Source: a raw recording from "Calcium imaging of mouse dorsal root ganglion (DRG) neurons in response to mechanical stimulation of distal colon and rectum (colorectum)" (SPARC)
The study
Colorectum, spinal nerves and T12 to S1 ganglia are kept connected ex vivo in 32–34°C Krebs solution. The colorectum is distended (15 and 60 mmHg), sheared by fluid flow (20–30 ml/min), then exposed to chemicals, to characterise and map its sensory neurons.

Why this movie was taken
It is one of many recordings, not chosen for its content. It shows the T13 ganglion of mouse 20200329 (female, 18.5 weeks, zymosan group; treatment not described). The file name indicates mucosal shear; onset times are not recorded. VGLUT2 neurons express GCaMP6f (brighter when calcium rises); few serve the colon. Top: widefield fluorescence, reduced in size. Bottom: same field, aligned, showing local rise over baseline relative to surroundings (black none, white 4%), lightly smoothed in space and time. It hides field-wide changes; focus shifts, movement or debris can light it up, and rings or crescents are probably dust. 175 frames, 0 to 34.8 s, one kept in 12, so brief events can be missed. Scale unknown; the record's pixel size and frame rate do not fit this file.

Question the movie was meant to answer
Does fluorescence of any neuron in this ganglion change during the mucosal shear recording, and if so where and when?

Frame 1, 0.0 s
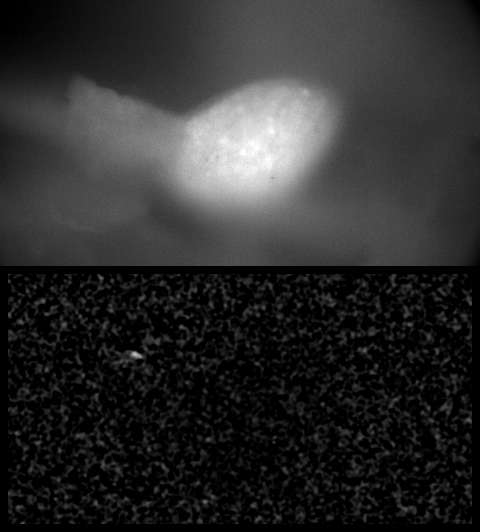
The T13 ganglion is a packed cluster of sensory cell bodies, and none shows a clear calcium rise at this moment. Each neuron is pseudounipolar: one axon branch runs to a peripheral target, the other to the spinal cord. In colonic afferents, which reach thoracolumbar ganglia mainly through the splanchnic nerves, fluid shear can deform endings in or near the mucosa. Mechanically gated channels then depolarise the ending, and spikes travel to the ganglion, where they can open voltage-gated calcium channels in the soma and brighten GCaMP6f. The experiment asks which few cells, among many serving skin, muscle and other organs, do this. Zymosan, a yeast wall preparation, is used elsewhere to sensitise colonic afferents, but this animal's treatment is unspecified.

The oval ganglion glows from summed resting GCaMP6f, with somata standing out as brighter grains over blur from deeper cells; the paler tissue joining one end is probably nerve or root with its sheath. Steady brightness reflects expression, cell density and resting calcium, so it does not identify active cells. In the change map the ganglion shows only weak noise. The one strong spot lies on the ragged border of the attached tissue, outside the cell-body mass, so slight tissue movement is likelier than neuronal firing. Whether shear has started is unknown.

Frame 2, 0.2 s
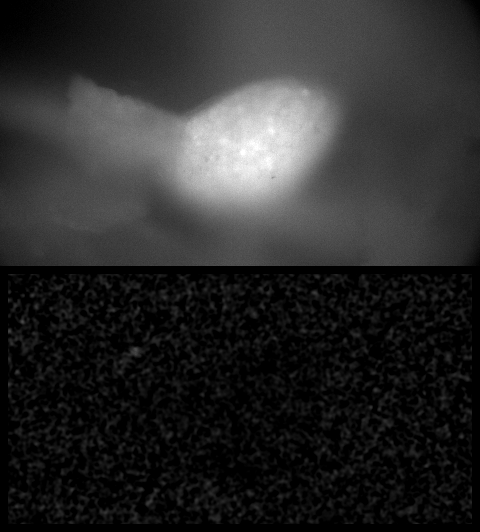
The T13 neurons stay at resting calcium: no soma in the ganglion rises above the map's noise over this 0.2 s. The resting grain of the cell bodies and a small dark speck on the surface keep the same place and sharpness, so the cell-body mass neither moves nor leaves focus noticeably, and the silence is not an effect of defocus.

The spot on the border of the attached tissue has nearly gone. GCaMP6f signals in DRG somata usually take 1 to 2 s to return to baseline (PMC6513768), as calcium is pumped out and buffered and the sensor releases it, so this fast loss, outside the cell-body mass, strengthens the earlier reading of tissue movement there. The fainter noise across the whole field is probably smoothing at the start of the recording, not neurons falling quiet. The silence cannot yet be read as insensitivity to shear, because flow may not have begun.

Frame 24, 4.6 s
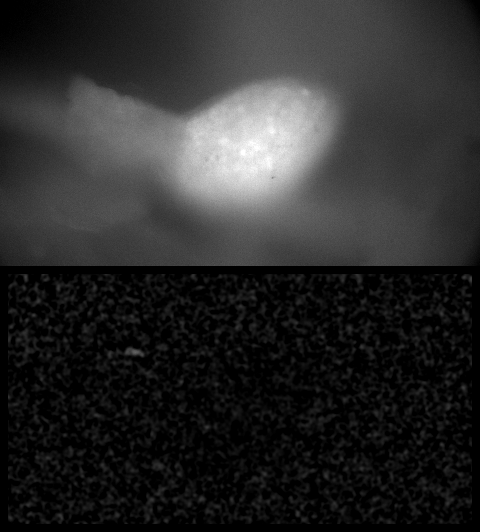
Most T13 neurons remain at resting calcium through 4.6 s, but three compact sites within the cell-body mass rise briefly, one after another. A site toward the attached tissue is raised from about 1.4 to 2.0 s and is gone by 2.4 s. A fainter one nearer the middle is raised from about 1.8 to 2.8 s. A third, in the half away from the attached tissue, jumps at 3.0 s by nearly 3% in the raw fluorescence and is back at rest by 3.6 s. In DRG somata a single spike usually raises GCaMP6f by more than about 3% (PMC6513768), so each rise could be one or a few spikes. Their separate times argue against one shared focus shift, but none has yet repeated, so they remain candidates rather than responses.

The border of the attached tissue keeps flickering in one place, stronger near 1.0 s and again from 3.2 to 3.8 s, then weaker, and its shape shifts between a patch and a thin streak along the edge. This recurrence supports tissue movement. Heartbeat and breathing are absent ex vivo, so bath flow is the likeliest driver, though a tug through the nerve from the colorectum is possible. The flicker therefore cannot date the onset of shear.

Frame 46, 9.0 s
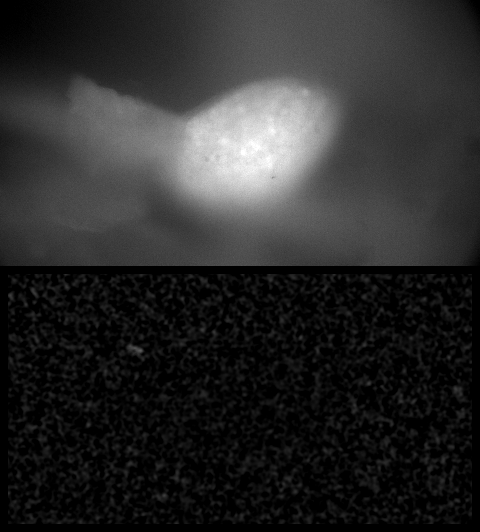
A T13 neuron in the half of the ganglion away from the attached tissue fires in short bursts, the first convincing response so far. Its compact, roughly soma-sized site, already weakly raised at 3.0 to 3.4 s, rises again at 5.0 to 5.4 s, dips at 5.6 s, then climbs to nearly 9% above baseline at 6.2 s and is back in the noise by 7.6 s. Return to exactly the same place makes a drifting particle unlikely. The steep rise, followed by a fall that halves about every 0.3 to 0.4 s, is what GCaMP6f does when a few spikes admit calcium that is then cleared.

A diffuse patch between this soma and the ganglion margin builds from about 4.8 s, is strongest at 5.2 to 5.4 s and again near 6.4 s, and fades by about 8 s. It is perhaps a deeper cell, but the ganglion also jolts slightly at 5.0 to 5.4 s, so a local focus change could make its first peak.

The border of the attached tissue brightens most at 8.0 to 8.2 s, after the compact soma is silent, so its movement does not readily explain the bursts. Shear, spontaneous firing or input from another organ could each drive them. The other somata show no clear rise.

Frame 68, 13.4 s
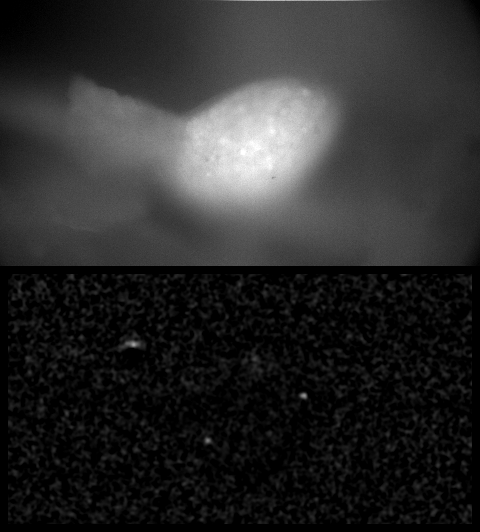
Two T13 neurons now fire in separate short bursts. In the half of the ganglion away from the attached tissue, the cell that burst at 6.2 s rises abruptly at 10.8 s, reaches about 8% above baseline at 11.0 s, decays to noise by about 12.4 s and jumps again at 13.2 s, already dimming at 13.4 s. Its repeated return to the same place makes a passing particle very unlikely. The gap fits calcium entering with a few spikes and being cleared before the next burst.

A second compact site, toward the attached tissue where a weak rise appeared at 1.6 s, rises at 12.2 s, peaks at 12.4 s, falls to noise by 13.0 s and returns at 13.4 s. It too behaves like a soma firing in brief volleys. A diffuse patch at the ganglion margin between the two builds from 12.0 to about 12.8 s and then weakens, possibly a deeper cell.

The cell bodies keep their sharpness, so focus does not explain these rises. The tissue border flickers whether the two cells are raised or silent, so movement there is not their source either. This clustering in time may reflect shear, but without its onset, spontaneous firing remains possible.

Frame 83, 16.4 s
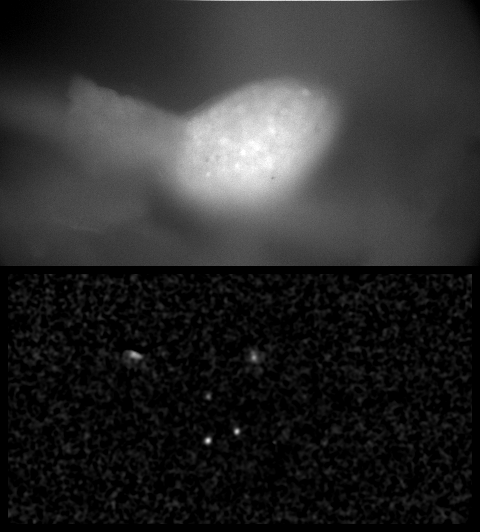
Several T13 neurons are now active together, the clearest evidence so far of afferent firing. The site toward the attached tissue dips at 14.0 s, brightens strongly to about 9% above baseline at 15.2 s, dips again at 15.8 s and is high once more at 16.4 s, where a small bright soma stands out in the raw fluorescence. That fits volleys arriving before calcium from the last one is cleared. A nearby soma climbs gradually from about 13.8 s, and a third site, faint from 14 s, peaks at 15.6 s and then eases. The cell in the opposite half bursts twice more, at 14.0 to 14.2 s and again at 15.4 s, and is nearly at rest by 16.4 s.

These separate time courses argue against a shared focus shift. Even slow C-fibre conduction over a few centimetres would take only about a tenth of a second, so the staggered onsets probably reflect endings with different thresholds or locations. This grouping favours a common stimulus, possibly shear, though its timing is unknown. The diffuse signal at the margin also strengthens, now centred closer to the edge than at 12 to 13 s, so it may come from more than one deep cell.

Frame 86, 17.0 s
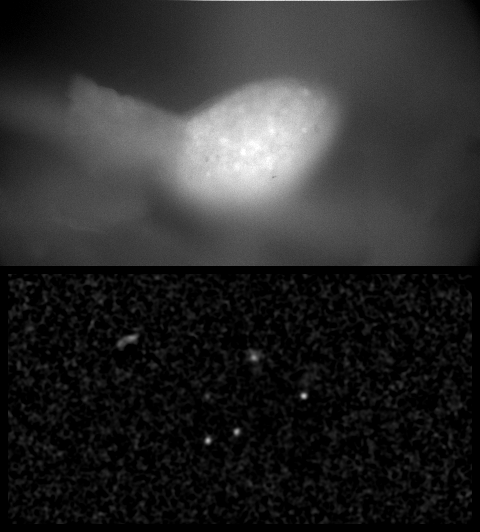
A T13 neuron in the half of the ganglion away from the attached tissue fires again: its soma is at rest at 16.8 s and more than 6% above baseline at 17.0 s, when it also stands out in the raw fluorescence. This is the cell that burst earlier, in the same place, now after intervals of roughly 1 to 2.4 s. The abrupt rise fits a short volley of spikes opening voltage-gated calcium channels in the soma; rhythmic spontaneous firing, input from another organ or uneven flow could drive it, though the unequal intervals fit a steady external pulse poorly.

Meanwhile the brightest soma toward the attached tissue holds until 16.8 s and then dims, as expected if spiking slows and calcium clearance gains. Its neighbour stays raised, suggesting continued firing, while the third cell keeps fading. The border streak vanishes and re-forms, but the cell bodies barely shift and these cells change in opposite directions, which favours separate calcium signals. The diffuse marginal patch persists.

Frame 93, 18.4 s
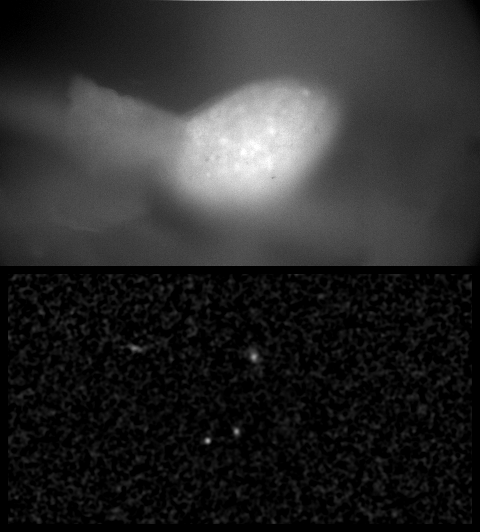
The T13 neurons are now firing in distinct patterns: two fire in bursts and one stays raised throughout. The brightest soma toward the attached tissue fades from 17.0 s nearly to noise by 17.6 s, then returns in the same place at 18.0 s and strengthens through 18.4 s. A pause in spiking would let pumps and buffers clear the calcium, and a new volley would then reload it. Its dimming at 17.0 s was therefore a gap between bursts, not the end of its response.

Its neighbour is strongest at 17.8 s and loses about two fifths of its rise by 18.4 s without reaching rest, so it probably slows but spikes often enough to keep some calcium in. The cell in the opposite half, at its peak at 17.0 to 17.2 s, decays steadily and is near noise by 18.4 s, a plausible GCaMP6f decay after a short burst. The third cell has gone quiet.

The border streak is similar at 17.6 and 18.4 s, when the bursting soma is nearly silent and then active, so movement does not readily explain it. The diffuse marginal patch persists, possibly a deeper cell. Shear remains a possible but unproven drive.

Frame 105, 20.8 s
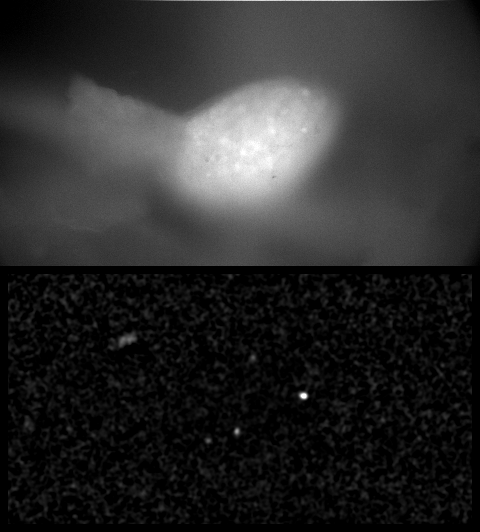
A T13 neuron in the half of the ganglion away from the attached tissue now gives the strongest calcium response described so far. Its soma is barely above noise at 18.8 s, jumps at 19.0 s and climbs to about 17% above baseline at 19.8 s, twice the size of any earlier burst. By 20.6 s the raw signal has fallen to about 7%, then turns up again by 20.8 s, when the soma is still distinct. It is the cell that burst at 17.0 s, in the same place. A climb lasting 0.8 s suggests a longer or faster spike train that loads calcium before it can be cleared, and the fall shows the firing slowing before it picks up again.

The bursting soma toward the attached tissue decays from 18.8 s to a low level by 19.6 s, then stays weakly raised with small bumps. Its neighbour stays raised and brightens near 20.2 to 20.4 s, probably still spiking. These opposite changes argue against a shared focus shift. The marginal patch weakens but has not gone. Shear could be recruiting the strong cell, but spontaneous firing or other input remains possible.

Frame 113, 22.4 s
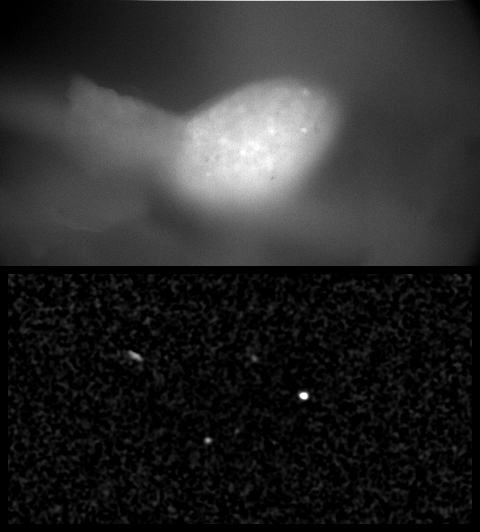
The strongest T13 neuron surges again before its calcium has cleared. The map saturates and hides it, but in the raw fluorescence the soma climbs from about 7% above baseline at 20.6 s to 15% by 21.2 s and nearly 18% at 22.0 s, easing to about 12% at 22.4 s. GCaMP6f should decay within a second or two without new calcium entry, so this cell has fired a second long volley on top of residual calcium from the first. The two peaks, 19.8 and 22.0 s, lie about 2 s apart, so its firing is still grouped in volleys, now long enough to merge.

The cells toward the attached tissue exchange roles. The long-active neighbour declines gradually after 20.4 s and is nearly at noise by 22.4 s, as if its spiking slowed and pumps cleared the calcium. The bursting soma, weakly raised until 21.4 s and then lower, returns from about 22.0 s and strengthens. Its timing differs from that of the strong cell, which weakens the idea that pulsing flow paces them all. Different endings may adapt differently to shear, but spontaneous firing remains possible.

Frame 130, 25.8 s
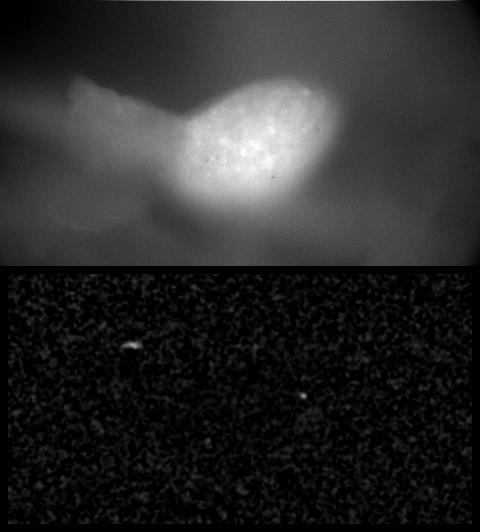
The most active T13 neuron fires one more long volley and then stops. In the raw fluorescence its soma falls to about 6% above baseline at 23.4 s, surges to 18% at 24.0 s, its highest value, and then declines steadily to about 7% at 25.0 s and 3% at 25.8 s, when it no longer stands out. The map stays near its ceiling and hides this third surge, which follows the peak at 22.0 s by 2 s. From 24.2 s the signal halves about every 0.7 s, roughly half as fast as after the single bursts, as expected if spiking has stopped or slowed sharply but a larger calcium load, or a few late spikes, delays recovery.

The bursting soma toward the attached tissue ends its volley earlier, fading by 23.6 s and reaching noise by 24.0 s, with only weak flickers near 25.2 and 25.8 s. The marginal patch is gone by 24.4 s, and the long-active neighbour stays quiet.

The other cell bodies keep their sharpness through 25.8 s, so focus does not explain the loss. Its endings may be adapting, or a stimulus, possibly shear, may have eased; the staggered endings do not tell which.

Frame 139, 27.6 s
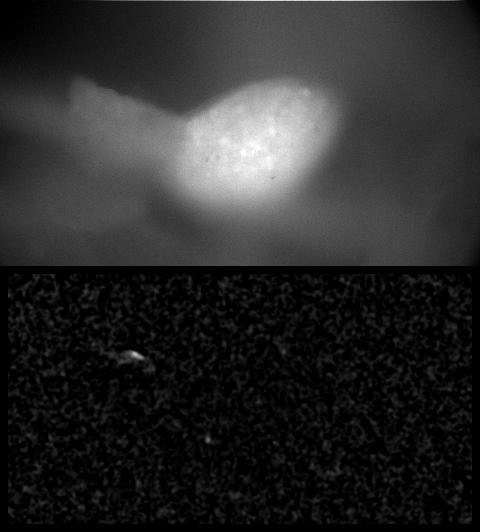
The strongest T13 neuron completes its return to resting calcium, and the ganglion is nearly silent for about half a second. Its soma dims through 26.4 s and is lost in the noise from 26.8 s onward. The slow last part of this fall fits pumps and buffers clearing the residual calcium after spiking stopped, perhaps with a few late spikes. At 27.6 s the cell bodies look at least as sharp as at 25.8 s, yet this soma stays dark, so focus loss alone is an unlikely explanation for its decline.

A small site toward the attached tissue, probably the bursting soma, is faint at 25.8 to 26.0 s, disappears, then reappears weakly at 27.6 s. A few new spikes could do this, but the border streak weakens and returns at about the same times, so movement is a real alternative here. The lull may reflect adaptation, easing shear or a pause in spontaneous firing.

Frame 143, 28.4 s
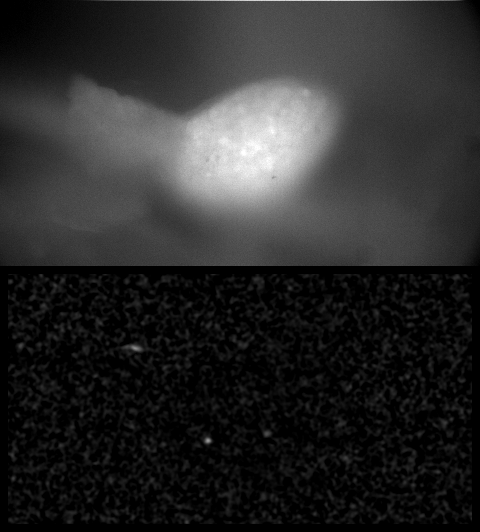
The bursting T13 neuron toward the attached tissue fires a new short volley, ending the lull. Its soma, faint at 27.6 s, is about 9% above baseline at 27.8 s and 8% at 28.0 s, when it also stands out in the raw fluorescence, then dims through 28.2 s to about half its peak by 28.4 s. This fast rise and slower fall fit a few spikes opening voltage-gated calcium channels, followed by clearance without much further firing.

The tissue border weakens from 27.8 to 28.0 s while this soma is at its brightest, so the weak signal at 27.6 s, for which I kept movement as a real alternative, was more likely the start of this burst.

A second, fainter compact site nearer the middle of the ganglion emerges by 28.2 s and is a little clearer at 28.4 s. It lies apart from the long-active neighbour and the third cell, at the place of the weak rise near 2.6 s, so it is probably another soma; it still needs confirmation. Renewed firing makes lasting silence after the lull unlikely, but whether shear or spontaneous activity drives it remains open.

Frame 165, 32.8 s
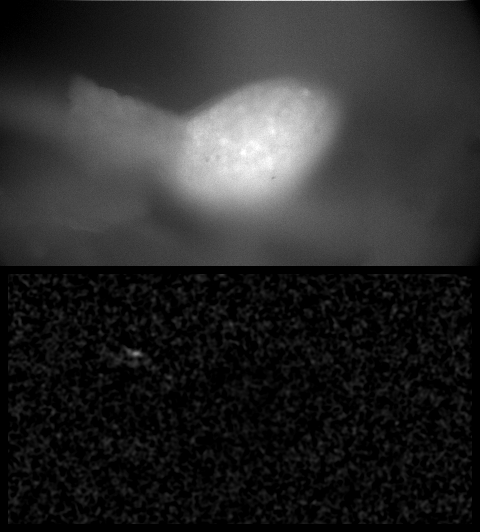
The bursting T13 neuron toward the attached tissue fires another, longer volley and then falls silent. Its soma is weak at 29.2 to 29.4 s, raised from 29.6 s and held at 6 to 7% above baseline until 30.6 s, when it is also distinct in the raw fluorescence, and lost in noise by 31.4 s. The peak is a little lower than at 27.8 s, but the plateau of about 1 s means renewed spiking keeps reloading calcium, which clears once spiking stops.

The fainter site nearer the middle of the ganglion stays raised until about 31.2 s and then fades. This persistence makes a weak discharge more likely than noise, though it could be a deeper cell. The long-active neighbour, quiet since about 23 s, rises weakly for under a second around 29.0 s, perhaps one or a few spikes.

From 31.6 to 32.8 s no soma is clearly raised, a second lull longer than the first. The tissue border is nearly quiet at 30.6 s and flickers again during this lull, so its movement does not produce the soma's signal. Slight softening at 32.8 s could hide weak activity, but the loss began earlier. Adaptation, easing shear or a pause in spontaneous firing could each explain the silence.

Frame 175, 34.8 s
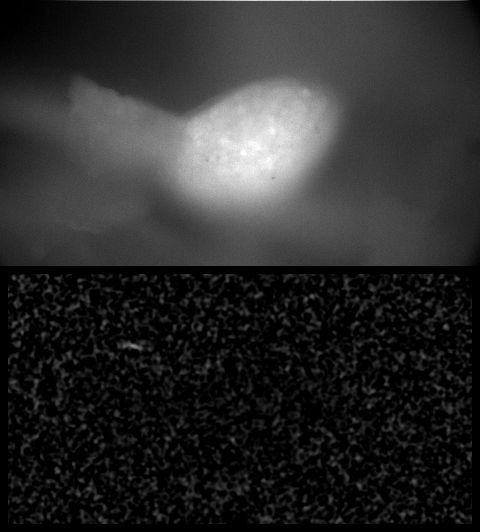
Two T13 neurons fire one brief discharge each as the recording ends, and the rest stay quiet. In the half of the ganglion away from the attached tissue, the earlier strong cell jumps at 33.4 s, peaks at about 4% above baseline at 33.6 s and is near noise by 34.2 s. The bursting cell toward the attached tissue rises at 33.4 s as well and fades by 34.0 s. Each lies exactly where it fired before, so one or a few spikes in each soma is likely. The tissue border also brightens at 33.6 to 33.8 s, but it peaks after both cells have risen, so movement is a weak alternative. Their shared onset could mean a common input, or chance. The coarser noise at 34.8 s is probably the end of smoothing, but it could hide weak activity.

Overall, a few somata changed fluorescence, in scattered short bursts from the first seconds and most heavily from about 11 to 31 s, some in bursts and some in longer discharges. Their separate time courses support neuronal firing. Without flow times or a control, the movie cannot attribute it to mucosal shear or identify the cells as colonic afferents.

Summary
T13 sensory neurons carry signals from peripheral endings to the spinal cord. When spikes invade a soma, voltage-gated channels can admit calcium and GCaMP6f brightens; pumps and buffers then clear the calcium. Most somata stayed at rest throughout. One cell in the half away from the attached tissue rose weakly at 3 and 5 s, burst at 6.2 s (about 9% above baseline), again at 11.0, 13.2, 14.2, 15.4 and 17.0 s, then surged three times, peaking at 19.8, 22.0 and 24.0 s (17 to 18%) without clearing in between, and decayed over about 3 s. Another, toward the attached tissue, was weakly raised at 1.6 s and burst irregularly from 12.4 s, most strongly around 15.2, 16.6, 18.8, 22.6, 27.8 and 30.4 s. Its neighbour climbed from about 14 s and stayed raised to about 22 s, and a third responded around 15.6 s. Lulls came at 26.8–27.4 s and 31.6–33.2 s; both main cells fired briefly at 33.4 s before the ganglion ended at rest. Spiking is inferred from calcium.

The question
Yes: a few somata, at least four, changed fluorescence, mainly from 11 to 31 s, with one clear burst already at 6.2 s. At 13.4 s one is raised in each half of the ganglion; at 18.4 s two neighbours toward the attached tissue and a diffuse marginal patch are raised. The 19–25 s frames show the longest response; the 0.0 and 34.8 s frames show no clear somatic signal. Different time courses in fixed places favour neuronal calcium over movement, which explains the flickering tissue border better. The movie cannot show that shear caused these changes or that the cells serve the colon. In two other recordings of this same plane, labelled as probable distension, the bursting cell and the marginal patch were active again, the strong cell fired only briefly, and the neighbour and third cell were silent. Activity of the first two is therefore not specific to shear. Splanchnic afferents that respond to both distension and mucosal stroking have not been found in mouse (PMC6288476), so spontaneous firing or another input is a serious alternative for them.

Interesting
1. The strongest neuron passed from separate bursts 1 to 2 s apart to three merged surges about 2 s apart, and its calcium then cleared about half as fast as after single bursts. Its volleys probably lengthened; sensitisation or stronger input, perhaps including gut contraction, could do this. I am fairly sure of the pattern, unsure of the cause. Colonic mucosal afferents are usually silent at rest (PMC6288476), which makes its early bursts worth explaining. Test: record flow, contraction and calcium together, with and without a contraction blocker.

2. Two neighbouring somata were active together at 18.4 s but exchanged roles around 22 s, and their fluctuations did not rise and fall together. This suggests separate endings or adaptation rates rather than tight coupling through satellite glia, which was absent by dye transfer in 3-month-old mice and appeared with age (PMC9916822). I am moderately sure. Test: repeat identical shear steps, recording single units and retrogradely labelling colonic afferents; add gap-junction blockers.

3. The diffuse marginal patch rose and faded over about 12 s, more slowly than the bursting somata, and its centre moved toward the margin as it grew. It could be two or more deep neurons; focus change is possible. My confidence is low. Test: use two-photon imaging with a calcium-insensitive reference, and silence nerve input with tetrodotoxin or nerve section, noting that resistant channels may persist.

